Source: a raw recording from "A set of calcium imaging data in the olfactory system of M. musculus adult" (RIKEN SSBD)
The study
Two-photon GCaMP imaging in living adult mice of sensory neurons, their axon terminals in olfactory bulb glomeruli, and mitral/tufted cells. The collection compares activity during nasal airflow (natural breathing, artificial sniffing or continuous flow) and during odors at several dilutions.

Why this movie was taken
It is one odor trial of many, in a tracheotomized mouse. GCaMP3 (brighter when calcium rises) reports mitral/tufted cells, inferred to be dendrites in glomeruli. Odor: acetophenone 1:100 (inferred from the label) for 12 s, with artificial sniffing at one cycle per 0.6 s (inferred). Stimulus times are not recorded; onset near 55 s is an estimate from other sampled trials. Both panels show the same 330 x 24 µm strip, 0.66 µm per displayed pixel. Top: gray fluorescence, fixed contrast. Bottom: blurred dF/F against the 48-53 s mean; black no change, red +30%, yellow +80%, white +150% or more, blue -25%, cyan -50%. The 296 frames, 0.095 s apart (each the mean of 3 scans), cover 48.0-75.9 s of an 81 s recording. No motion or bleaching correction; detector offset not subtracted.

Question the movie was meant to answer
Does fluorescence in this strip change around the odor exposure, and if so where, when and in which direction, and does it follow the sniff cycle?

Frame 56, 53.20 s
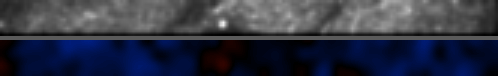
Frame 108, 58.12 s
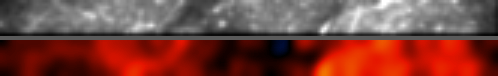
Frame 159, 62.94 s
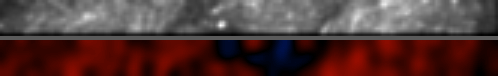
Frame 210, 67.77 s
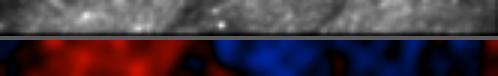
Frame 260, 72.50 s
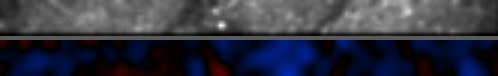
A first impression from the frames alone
Suppression starts as a small core during odor and later covers most of the middle glomerulus. Frames: by 57.55-58.12 s one small patch is already at or below its 48-53 s value, although the territory average is still positive and both neighbours are strongly excited. The same patch stays low at 59.16, 59.92 and 61.52 s, is wider at 62.28 and 66.25 s, and by 67.77-67.86 s nearly the whole territory is below baseline. The notes used the territory average, which hides this early core and dates the fall to about 65 s. Inference: mitral/tufted dendrites here may be suppressed within about 2.5 s of odor onset, with the edges masked by scattered light from the bright neighbours. The apparent spread would then be partly unmasking as the neighbours adapt. Alternatives are real sub-glomerular inhibition that spreads, or slow focal drift over one structure.

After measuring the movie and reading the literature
Patch turns dark uniformly, not by spreading
In a patch of mouse olfactory bulb between two odor-excited patches, the same small spot brightens least in 4 of 4 trials and so dims below its starting level first, but its apparent spread looks like one fixed pattern fading while the whole patch dims, rather than dimming that travels outward.

What cannot be decided comes first. There is no reference dye, z-stack, receptor block or second odor, so cause is untested, and the one available test of a constant veil of neighbour light came out mixed: the slope of rim-minus-core on the dark gap in the sniff band is positive during odor in 4 of 4 trials but negative before and after in 4 of 4. The gap also beats a plain mean time course in only 3 of 8 held-out comparisons.

What is seen is firmer. Between two odor-excited territories, one small spot is the least excited in 4 of 4 trials, at x 280-283, with map correlations of 0.81-0.94. It is at baseline, not below it, when the reader first marked it: +0.017 in the blurred panel and -0.022 in a smaller gray-panel region. Its sustained fall begins at 60.3 s in trial 24 and 64.6 s in trial 21, but only at 67.5-68.1 s in 25 and 22. By 68-72 s at least 93% of the territory is below baseline in 4 of 4.

The spread needs no travelling inhibition. Later maps are a shrunken copy of the early map plus a uniform fall, with R2 0.54-0.83 in three trials and 0.28-0.48 in trial 22, where the area below zero is underestimated. After odor the minimum no longer sits at the core. Whether the fading pattern is neighbour light or real rim excitation is open. If all the gap signal is a veil, the core is at -0.05 to -0.08 about 2.5 s after the estimated onset in 4 of 4; with half, or with a dark edge as veil, it is near zero in two trials and about -0.03 in two. Early suppression is therefore possible, not shown.

Could processing have produced it? The color thresholding turns a smooth uniform fall into a growing blue area, which is a large part of the impression. Single frames sample the sniff cycle. The 4 µm blur did not create the core, since the gray panel gives the same trend, but that panel is also smoothed. The baseline window changes the level (trial 24 by about 0.03), and the unsubtracted offset shrinks dF/F by about 1.4 times in the territories. Lateral shifts predict at most -0.4% in the upper core; axial shift and blood absorption remain untested.

Suppressed and biphasic mitral/tufted glomeruli are known (PMC11908152, PMC8059884), and sensory-axon microdomains too (PMC6265328). What is left is one field's repeatable core-rim pattern and a caution: a territory average may misdate suppression when neighbours are bright. The probable source paper was not readable.

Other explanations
1. Real sub-glomerular inhibition that spreads (about 10%). For: fixed spot in 4 of 4, core columns first to zero, poor static fit in trial 22. Against: static fit good in 3 of 4; no consistent core after odor.

2. Real adapting excitation at the rim over a uniform fall (about 30%). For: patchy, repeatable rim; failures of the constant-veil test. Against: nothing decisive; not separable from light mixing here.

3. Unmasking of an optical veil (about 45%; see best explanation).

4. Lateral drift: under 3%. Nearby bright spot moves up to about 0.9 µm; predicted effect in the upper core -0.004 to 0, measured -0.03 to -0.09 at 66.9-69.9 s. In the lower core predicted effect is positive, so it opposes the dip.

5. Axial drift (about 5%). For: not measured; lateral shift is largest in 21 and 24, where the dip is strongest. Against: timing and map repeat, level recovers by 72-76 s.

6. Hemodynamic absorption contributing to the late 3-9% dip (about 10%): slow, outlasts odor, untested.

7. Bleaching: rejected, signals recover.

8. Display choices: see full report. Baseline window matters in size: with a 53-55 s baseline the trial 24 core is +0.068 at 57.4-58.3 s and -0.026 at 59.5-62 s.

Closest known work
Nearest opened: PMC11908152 (passages). Two-photon M/T glomeruli, acetophenone among the odors; excited and suppressed glomeruli coexist, suppression grows with excitation; notes that epifluorescence mixes neighbouring pixels more than two-photon. Same: suppressed glomerulus among excited ones, mixing as a concern. Differs: awake mice; no core-rim time course in the passages read.

PMC8059884 (passages): M/T glomerular glutamate and calcium, artificial inhalation; suppressive (7.2%) and biphasic (3.5%) glutamate responses; calcium suppression nearly always with reduced glutamate. Same: excitation then suppression. Differs: no within-tuft map found.

PMC6265328 (passages): functional microdomains in about 4.8% of OMP+/- glomeruli. Differs: sensory axons, odor tuning.

PMC3610170 (passages): M/T glomeruli with diffuse lateral activity and global-average subtraction. Differs: no local core.

PMC4585128 (passages): habituation from reduced peripheral input. Differs: wide-field, later stimuli.

PMC5890244 (abstract only): sister M/T cells with diverse excitation and inhibition. Differs: no tuft map.

Left as new: only the repeatable core-rim pattern in one middle territory (1 field, 4 trials) and its effect on dating suppression.

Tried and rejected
- Lateral motion as cause: predicted effect too small.
- Bleaching, duplicated frames, saturation: not found as causes.
- My first claim that the veil-corrected core is flat through odor: withdrawn. Trial 24 deepens from -0.051 to -0.107 and trial 22 from -0.046 to -0.065.
- Gap signal as proof of scatter: in-sample fits good, held-out gain in 3 of 8, sniff-band slope reverses outside odor in 4 of 4, slow-band slope mixed.
- Right gap as veil: it overlaps the bright right glomerulus and gives up to -0.172 in the core, so it over-subtracts and was not used to date onset.
- Regressing out neighbours to isolate the own signal: time course depends on the regressors.
- Reduced sniff-locked amplitude as a sign of suppression: lower during odor in 3 of 4, slightly higher in trial 21.
- First motion script failed on a library argument.

